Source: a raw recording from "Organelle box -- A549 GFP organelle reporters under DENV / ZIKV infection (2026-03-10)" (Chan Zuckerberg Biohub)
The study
Live A549 human lung adenocarcinoma cells, each well carrying one GFP-tagged organelle marker, were imaged in 3D every 6 h on a spinning-disk confocal in two uninfected wells, a dengue well and a Zika virus well. The collection allows organelles and cell shape to be compared between conditions.

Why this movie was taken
It is one of 16 fields with this marker from the dengue well, C4; it was not chosen for what it shows. Left, grey: GFP-tagged SLC3A2, a plasma membrane marker, as a maximum projection that may not span the whole cell depth (gamma 0.7, fixed contrast; the brightest parts can saturate). Right, grey: label-free phase of the same field, one plane, reconstructed from brightfield. There are only 4 frames, at 0, 6, 12 and 18 h after the first; 0.353 µm per pixel. Virus was added a few hours before filming; exact time and dose are not given. No channel shows which cells are infected. Cells can move, divide or detach unseen between frames. Bleaching, drift and focus were not corrected. Fields of one well may overlap and are not independent replicates.

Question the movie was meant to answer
Do the SLC3A2 signal, cell shape or cell number change over 18 h in the dengue well, and does any change differ from that in uninfected or Zika wells?

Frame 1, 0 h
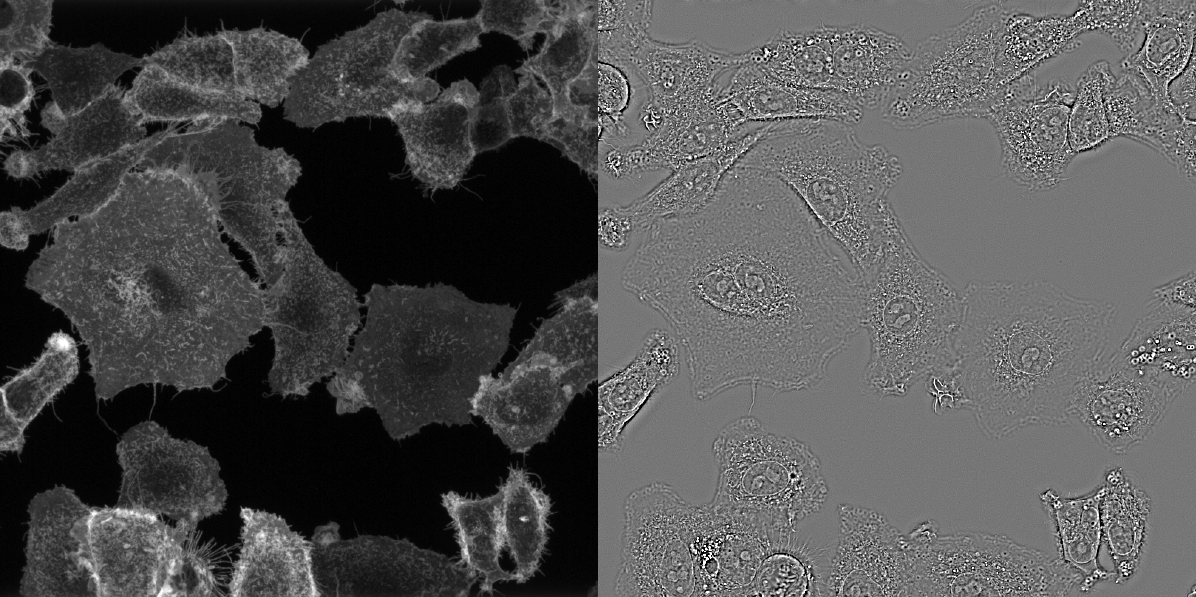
These A549 lung epithelial cells carry GFP on SLC3A2 (CD98 heavy chain), a single-pass glycoprotein that pairs with light chains such as LAT1 to bring them to the surface for amino acid exchange, and that also binds integrins, linking nutrient supply to adhesion. Dengue virus is known to enter by endocytosis and replicate on ER membranes, so any change in this marker would probably be indirect, through altered protein synthesis, trafficking, adhesion or cell death. The movie asks whether surface signal, shape or cell number shifts over 18 h.

A few hours after virus addition, most cells are attached and spread in a loose, subconfluent sheet. SLC3A2 outlines their edges, the short microvillus-like projections on their surfaces, and fine filopodia or retraction fibres, two of which reach from the giant flat cell toward a neighbour. The giant cell already has two nuclei and covers about 4,300 µm²; the tangle beside them is probably clustered surface folds, though internal membrane is possible. Compact cells look brighter than thin ones, at least partly because folded and steep membrane stacks up in projection, so brightness is not simply expression. Phase shows intact nuclei with nucleoli in the spread cells, at least two rounded cells with SLC3A2-lined retraction fibres that may be in mitosis, and discrete round vesicles or droplets in two neighbouring cells at the right edge. None of this identifies infection; this variety is the baseline.

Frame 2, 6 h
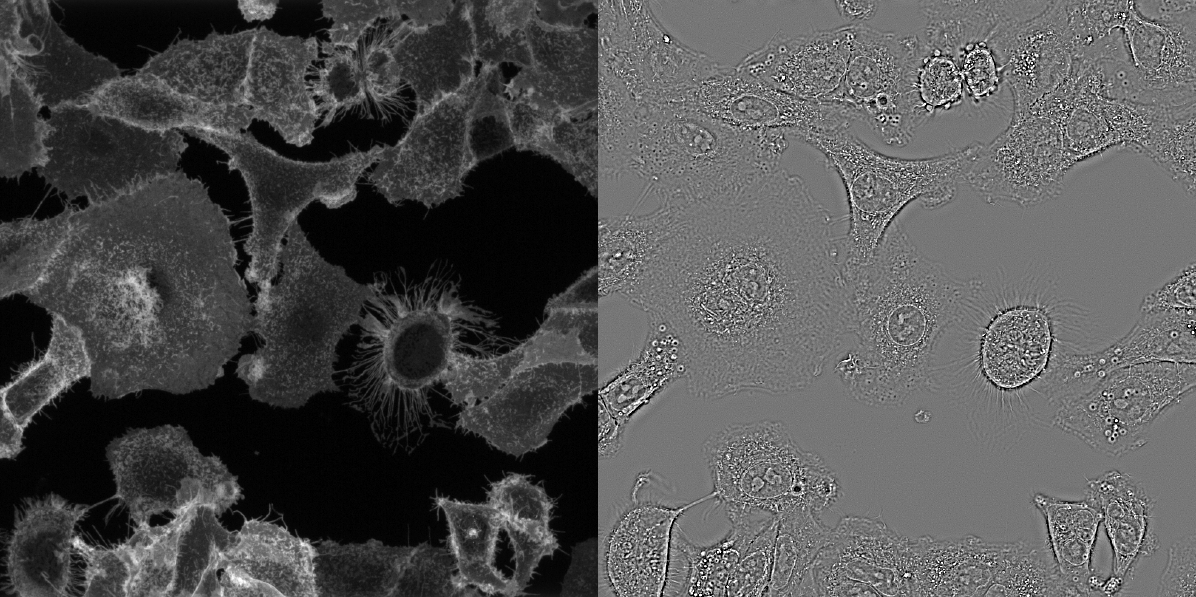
The sheet is still growing and rearranging, with signs of cell division at three sites. The flat cell beyond the giant cell's neighbour has probably rounded up for mitosis: a compact cell now sits in its place, ringed by SLC3A2-lined retraction fibres that seem to mark its former footprint, and phase shows no clear nucleus. In dividing cells, cortical actomyosin tension and osmotic swelling drive rounding, while integrin-anchored fibres keep the cell attached and guide respreading (PMC7614879). A spread cell at the lower left has also drawn in behind a fringe of short fibres and lost its visible nucleus, so it is probably entering mitosis too. Near the top, two small rounded cells lie side by side with fibres and marginal blebs, probably daughters just dividing. Early death could also round cells, but none of these sites shows fragmentation.

The cell beside the giant cell has pulled into a concave-edged, three-armed shape, suggesting contraction between remaining adhesions as it migrates. The giant cell's surface projections have thinned near its margin, while the bright part of its perinuclear tangle has grown from roughly 70 to 250 µm² without a rise in the cell's total signal, suggesting membrane redistribution rather than more SLC3A2. None of this is specific to dengue.

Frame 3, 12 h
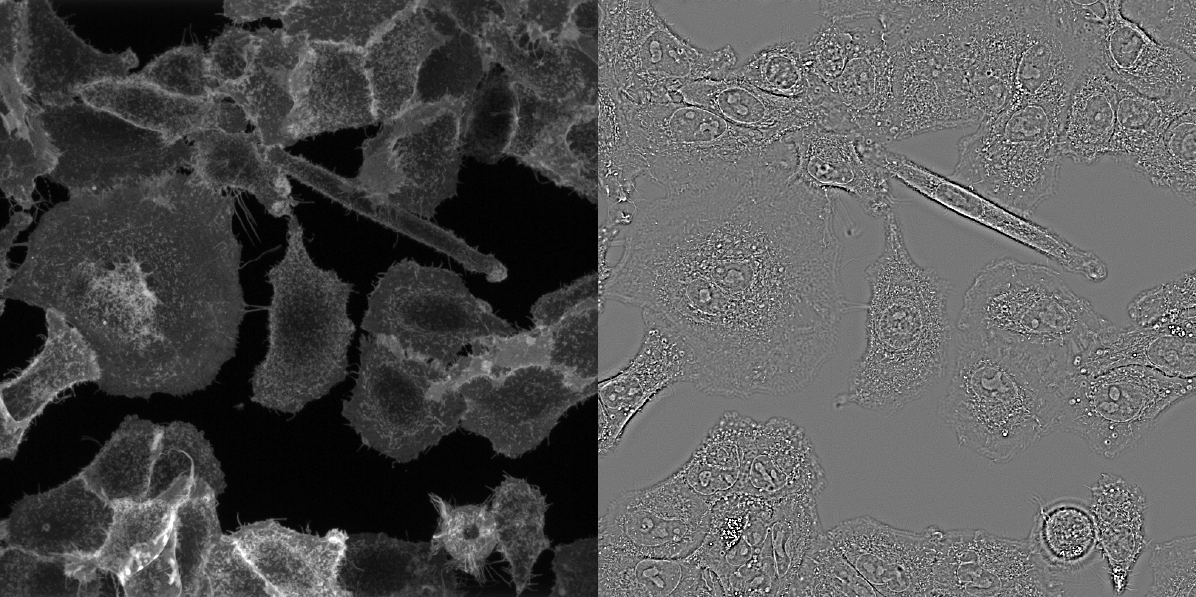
Divisions that were under way have very probably finished. Two spread, nucleated cells now occupy the footprint of the cell that rounded beyond the giant cell's neighbour, which supports mitosis over early death; its long retraction fibres are gone, as expected if the daughters respread along them and rebuilt adhesions. The lower-left rounded cell has likewise given way to two nucleated cells. Just above them, a cell that had one nucleus is now two nuclei split by an SLC3A2-bright seam, so it has probably divided unseen. At the top, flat nucleated cells lie where the small rounded pair was, consistent with daughters settling in. Near the bottom right, one cell of a spread pair has newly rounded, keeping short fibres; mitotic entry is likely, but death is not excluded.

The three-armed cell has left its old footprint, which now holds both a compact, concave-edged cell trailing straight retraction fibres and a thin spindle with a ruffled tip. Either could be that cell, or both could be its daughters. The cell below has narrowed, leaving fine tethers to the giant cell, whose tangle is intact but whose flat lamella is about 20–30% dimmer than at 0 h. Typical SLC3A2 signal across the field is only about 10% lower, so a general loss is not yet clear.

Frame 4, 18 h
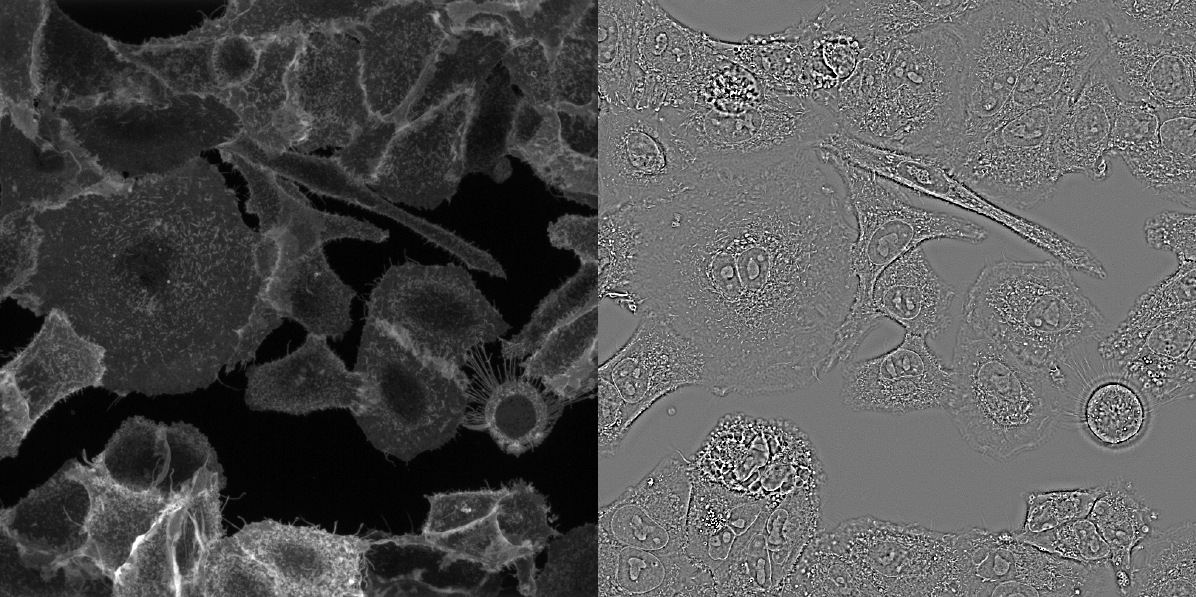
The dengue-well cells keep dividing, but SLC3A2 has now dimmed. The cell that rounded at 12 h near the bottom right has very probably divided, because three compact, nucleated cells now sit where there were two. The narrowed cell beside the giant cell has probably divided unseen too, leaving two smaller cells joined by a short bridge, with a three-armed cell now overlapping the upper one. Another cell has rounded within a halo of SLC3A2-lined retraction fibres and shows no clear nucleus, so mitosis is likely.

Typical SLC3A2 signal over cell-covered area is about a quarter below 0 h, most of the fall coming in this interval. Flatter cells could contribute, and so could less synthesis, since dengue is known to repress host translation in A549 cells (PMC5225315), but infection is not shown here. The binucleate giant cell has lost its tangle and carries short projections over its surface; its total signal fell about 30% since 12 h at similar area, so spreading of folds alone does not explain the change. The cell at its flank kept its brightness, which argues against uniform bleaching.

A honeycomb of large vesicles now surrounds both nuclei of the lower-left pair, and vesicles crowd at least one cell in the upper sheet. Swollen ER or endosomes, stress or early death could produce them, and dengue might contribute. The round bodies seen at 0 h were smaller and discrete, so they are not a clear precedent.

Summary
SLC3A2 (CD98 heavy chain) brings amino acid transporters to the cell surface and binds integrins, so in these A549 cells it outlines membrane folds, filopodia and retraction fibres. At 0 h most cells were spread in a loose sheet. By 6 h one flat cell had rounded inside a fan of fibres, a lower-left cell was rounding, and a small rounded pair lay in the upper sheet. By 12 h spread, nucleated cells occupied these sites, as expected if retraction fibres hold mitotic cells in place and guide daughters as they respread, and a further lower-left cell had probably divided unseen. A cell near the bottom right rounded at 12 h and had very probably divided by 18 h, when another cell had rounded. A cell near the giant cell became three-armed at 6 h; at 12 h a compact cell and a thin spindle shared its footprint, so its fate is uncertain. The giant binucleate cell stayed spread; its perinuclear tangle was dense at 6 and 12 h and gone by 18 h, as its SLC3A2 signal fell. A honeycomb of large vesicles surrounded the nuclei of a lower-left pair at 18 h.

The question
Partly answered. SLC3A2 stays on cell surfaces, but its typical signal over cell-covered area falls by about 24% in 18 h, mostly after 12 h. Two other dengue fields fall by 16% and 23%, and one Zika field by 11%, whereas one field from each of two uninfected wells rises by about 20%. This suggests lower SLC3A2 signal in the dengue well, but it rests on one dengue well, few fields and a projection affected by cell thickness and density; infected cells cannot be identified. Individual shapes change strongly, mostly as expected from migration and division. Cells cover more of the field over time (63 to 79% here, 63 to 82–84% in the other dengue fields, 53–55 to 85–88% in uninfected, 55 to 65% in Zika), but cells cross the edges and were not counted, so net growth is unmeasured. Widespread death is not evident here.

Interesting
1. The giant cell's tangle condenses, then disappears between 12 and 18 h while the cell stays flat. Its total SLC3A2 signal falls about 40% over 18 h, yet an adjoining cell keeps its brightness. Surface folds may have spread out, but loss or reduced supply of SLC3A2 is also needed, unless a focus or depth effect is responsible. Confidence is moderate for the fall, low for its cause. Filming every few minutes with an actin reporter, a surface-only SLC3A2 antibody and dengue NS3 staining would separate these.

2. The vesicle-crowded pair in the lower-left cluster at 18 h shows no matching bright SLC3A2 rings. The vesicles may therefore come from ER or late endosomes rather than fresh plasma membrane, but the projection could miss or blur rims, and SLC3A2 could be sorted away. Similar honeycombs appear in both other dengue fields examined and at a smaller scale in Zika, but not clearly in the two uninfected fields, where a few cells do hold many small vesicles. Confidence in a link to infection is low, because they were not scored blind. ER and LAMP1 markers, dextran uptake and NS3 or double-stranded RNA staining would test origin and link.

3. The cell rounded at 18 h has long fibres mainly on one side, unlike the radial fan at 6 h. Adhesion before rounding may have been polarised and might orient division. The observation is clear but its meaning is speculative. Fast imaging of spindle angle on micropatterns, with integrin perturbation, would test it.

